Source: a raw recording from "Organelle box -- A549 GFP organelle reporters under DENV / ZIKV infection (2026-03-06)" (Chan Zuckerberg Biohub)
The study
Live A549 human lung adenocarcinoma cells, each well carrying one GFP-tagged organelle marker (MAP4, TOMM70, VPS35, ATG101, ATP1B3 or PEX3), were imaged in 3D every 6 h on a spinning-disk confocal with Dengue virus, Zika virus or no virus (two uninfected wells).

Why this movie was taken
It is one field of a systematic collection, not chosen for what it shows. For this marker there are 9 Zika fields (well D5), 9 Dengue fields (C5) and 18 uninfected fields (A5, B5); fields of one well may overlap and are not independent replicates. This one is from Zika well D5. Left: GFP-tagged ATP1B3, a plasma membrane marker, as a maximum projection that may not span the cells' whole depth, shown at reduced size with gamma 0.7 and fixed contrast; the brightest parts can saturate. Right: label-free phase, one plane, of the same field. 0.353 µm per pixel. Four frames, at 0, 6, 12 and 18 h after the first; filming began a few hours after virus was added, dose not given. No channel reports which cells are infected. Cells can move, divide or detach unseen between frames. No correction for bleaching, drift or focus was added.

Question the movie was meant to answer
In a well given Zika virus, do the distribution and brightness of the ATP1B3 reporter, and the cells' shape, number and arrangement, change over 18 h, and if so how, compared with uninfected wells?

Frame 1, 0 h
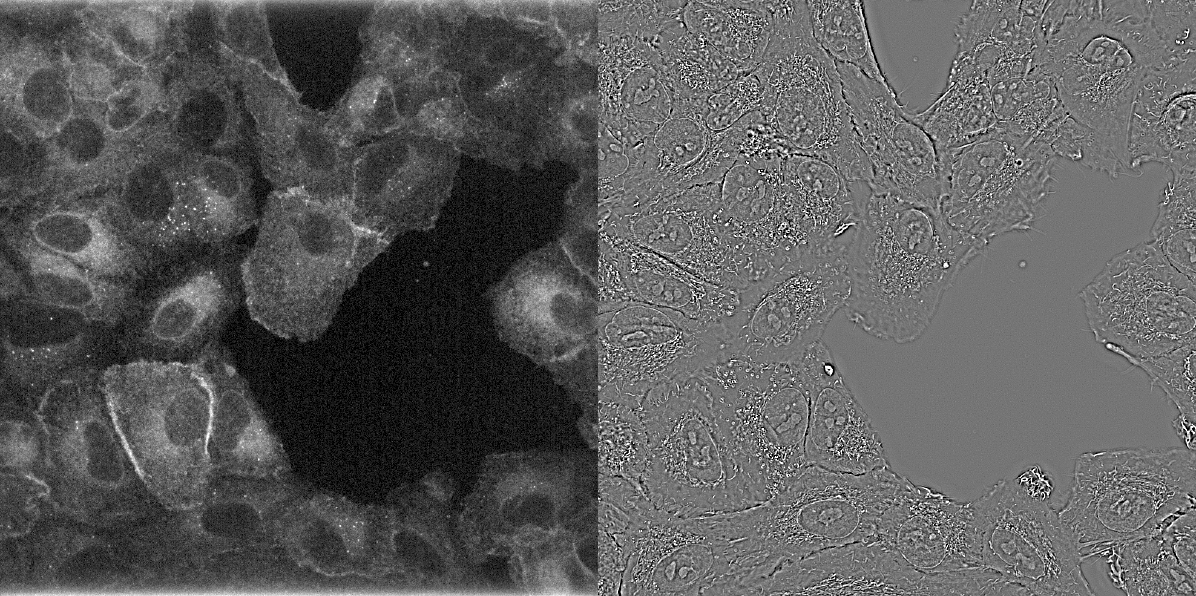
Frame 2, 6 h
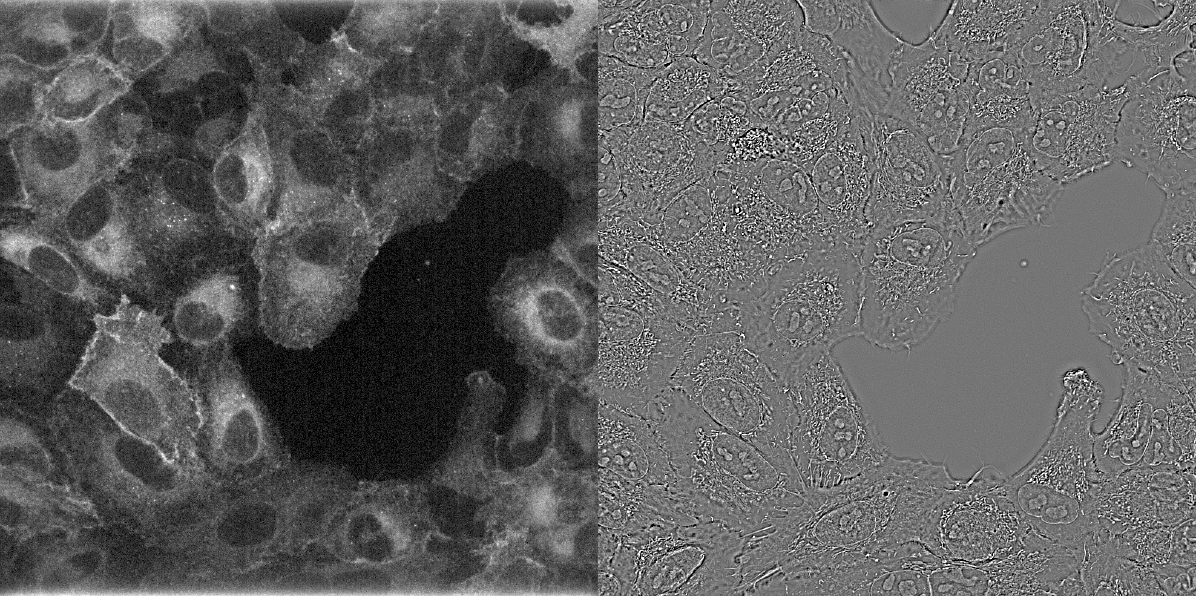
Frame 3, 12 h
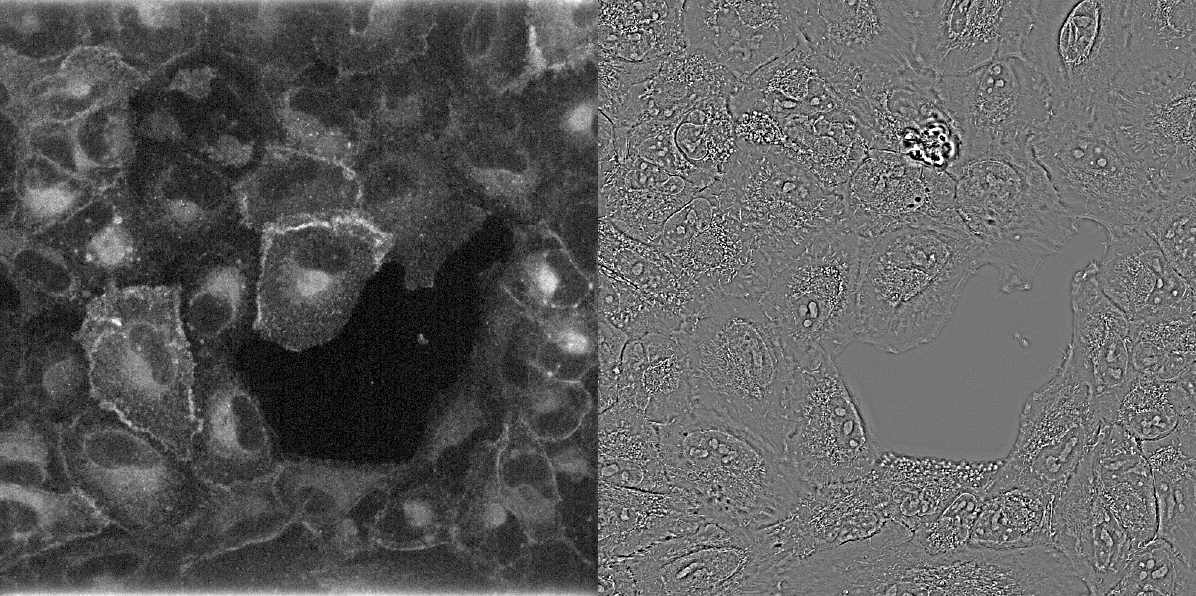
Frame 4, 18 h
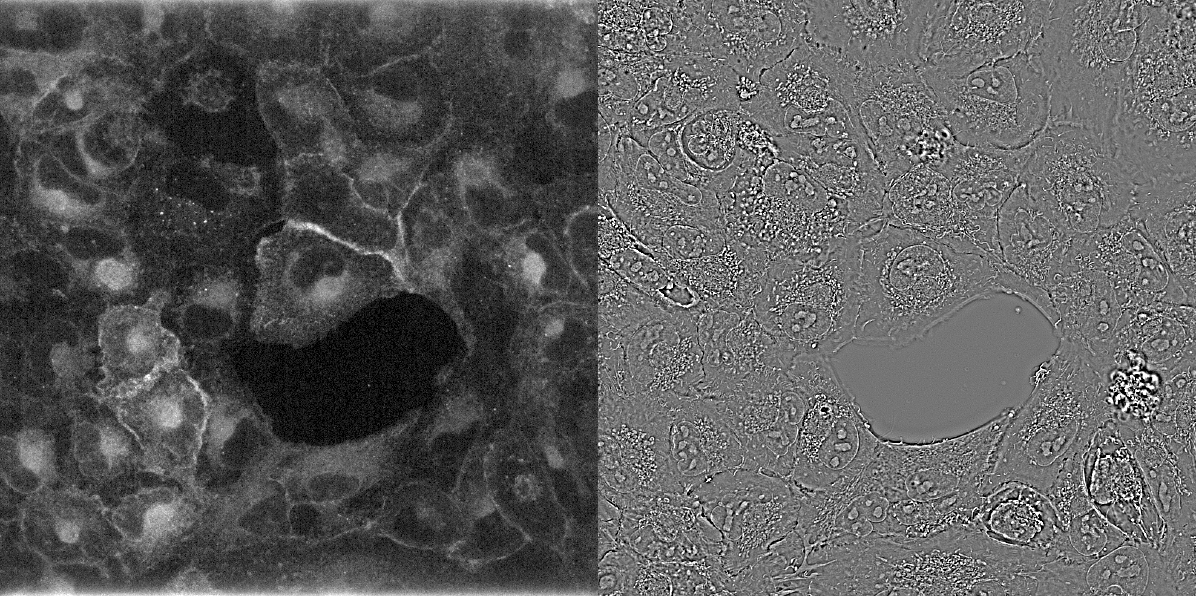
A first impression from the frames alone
Diffuse perinuclear ATP1B3 condenses into compact juxtanuclear masses that multiply with time. The frames show broad perinuclear haze at 0–6 h giving way to dense, rounded masses at 12–18 h. Earlier counts had foci per cell area rising in this field and one other Zika field but flat or falling in four uninfected fields. Zika is known to gather ER beside the nucleus, and ATP1B3 assembles in the ER, so trapped pump subunit in that compartment is a reasonable inference. A compacted Golgi or recycling compartment remains possible. Both Zika fields share one well.

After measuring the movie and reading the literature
Pump subunit gathers beside nuclei after Zika, dengue
In three of three fields of lung cells given Zika or dengue virus, compact bright masses of a fluorescent cell-surface pump subunit beside the nucleus at least doubled over 18 hours, against none of three uninfected fields, though what the masses are made of was not tested.

What could not be tested comes first: no file shows which cells are infected, marks ER or Golgi, measures ATP1B3 at the surface or gives cell thickness. Cause and compartment are therefore inferred.

ATP1B3 is a beta subunit of the sodium pump, made in the ER and working at the cell surface (established knowledge). In ordinary cells here it shows as junction lines, a faint nuclear rim and a haze beside the nucleus. In the Zika field that haze condenses: by 12-18 h many cells carry a rounded, bright mass, often against an indented nucleus (by eye).

In the one cell followed, peak contrast rises from 1.47 to 4.02 and half-height area shrinks from 253 to 96 µm². Its total signal halves, so part of the contrast is loss around the mass, though the core brightens to 12 h.

Compact blobs per cell area at least double over 18 h in 3 of 3 virus fields (two Zika, one dengue) and 0 of 3 uninfected: 2.2, 2.1 and 3.3 fold against 0.7, 1.4 and 0.6. Strict counts at 18 h are 16, 11 and 17 against 0, 0 and 0.

Several results pull the other way. Virus fields already start higher. Neither Zika field rises at every step. At a loose cut uninfected fields rise too, only less. One strict setting of the first detector shows almost no rise in Zika_3. And a cluster of lobed-nucleus cells in an uninfected field has such masses. So the difference lies in compactness, and it is neither Zika-specific nor strictly absent without virus.

A maximum projection brightens thick regions, and could turn a local thickening into a mass. All fields share it, and an uninfected field at 94% cover lacks the strict blobs, which argues against crowding but does not exclude virus-induced thickening.

The best explanation is the known flavivirus gathering of ER, with Golgi, beside the nucleus, carrying ATP1B3 along. Nearest in print is Zika's juxtanuclear ER compartment; a dense perinuclear ER crescent and rising perinuclear ER signal in live dengue-infected cells agree. ER retention of this kind of subunit has a precedent under high CO2. "Trapped" goes beyond the data: surface lines persist and export was not measured. Golgi remains possible.

The record has no paper or analysis. What is left as new is the cargo, in live A549 cells, with both viruses, from one well each. Stains for dsRNA or NS3, calnexin and GM130, a surface assay and z-stacks would decide.

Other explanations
1. Golgi or recycling compartment holding ATP1B3, rather than ER: about 20%. For: single juxtanuclear spot. Against: half-height area of 96 µm² in the leading cell, and Golgi in Zika-infected cells is reported dispersed, on the compartment surface or at its core. It may coexist with the main explanation.
2. Thicker, rounder or crowded cells, made bright by the maximum projection: about 10%. For: small crowded cells show masses uninfected; the leading cell's outline shrank 15%; thickness was not measured. Against: uninfected2_8 reaches 94% cover at 18 h, like Zika_5 at 91%, yet has 0 blobs >1.6 against 16.
3. Well or reporter-clone difference unrelated to virus: about 4%. For: virus fields start higher. Against: both virus wells rise and neither uninfected well rises comparably. Not excluded with one well per virus.
4. Dying-cell collapse, bleaching, saturation or display artefact: about 1%. Nuclei and nucleoli are visible in cells with masses (by eye, not counted).

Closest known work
Nearest: PMC13517270 (opened in passages): Zika builds a large compartment beside the nucleus from remodelled ER, around the centrosome, with Golgi recruited; glioma-line cells. Same position and form. Left as new: the cargo (ATP1B3), the A549 cells followed live, and dengue beside Zika.
PMC9640912 (opened): live dengue-infected U2OS cells gain perinuclear ER signal over 20 h, uninfected do not. Closest in kinetics; engineered ER marker, not a plasma-membrane protein.
PMC7708840 (opened): Zika turns central ER into a dense perinuclear crescent with dsRNA, NS2B and NS4B; ER markers in U87.
PMC8435300 (opened): Zika factories of deranged ER with Golgi barely visible.
PMC7073107 (opened): high CO2 makes the pump's beta subunit stay in the ER in alveolar epithelial cells, A549 among the cells used; no virus.
PMC7363852 (opened in passages): pump inhibitors block Zika replication; the passages returned show no localisation.
PMC10698153 (word search only): no match for ATP1 or ATPase; its protein tables were not seen.

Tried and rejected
First detector used a loose cell mask that took in background and picked up cell edges in sparse uninfected fields at 0 h; its areas are unreliable. Replaced by one with a tighter mask and gap-edge exclusion: same direction at 18 h, but the loose cut separates groups weakly, and rises in uninfected fields too. Zika specificity rejected: Dengue_7 shows it as strongly. Strict absence from uninfected cells rejected. My earlier wording that the fields start alike, and that the leading cell stayed as spread, was wrong and is withdrawn. A permutation on six fields (1 in 20) is not relied on because fields share wells. Two last searches were refused.

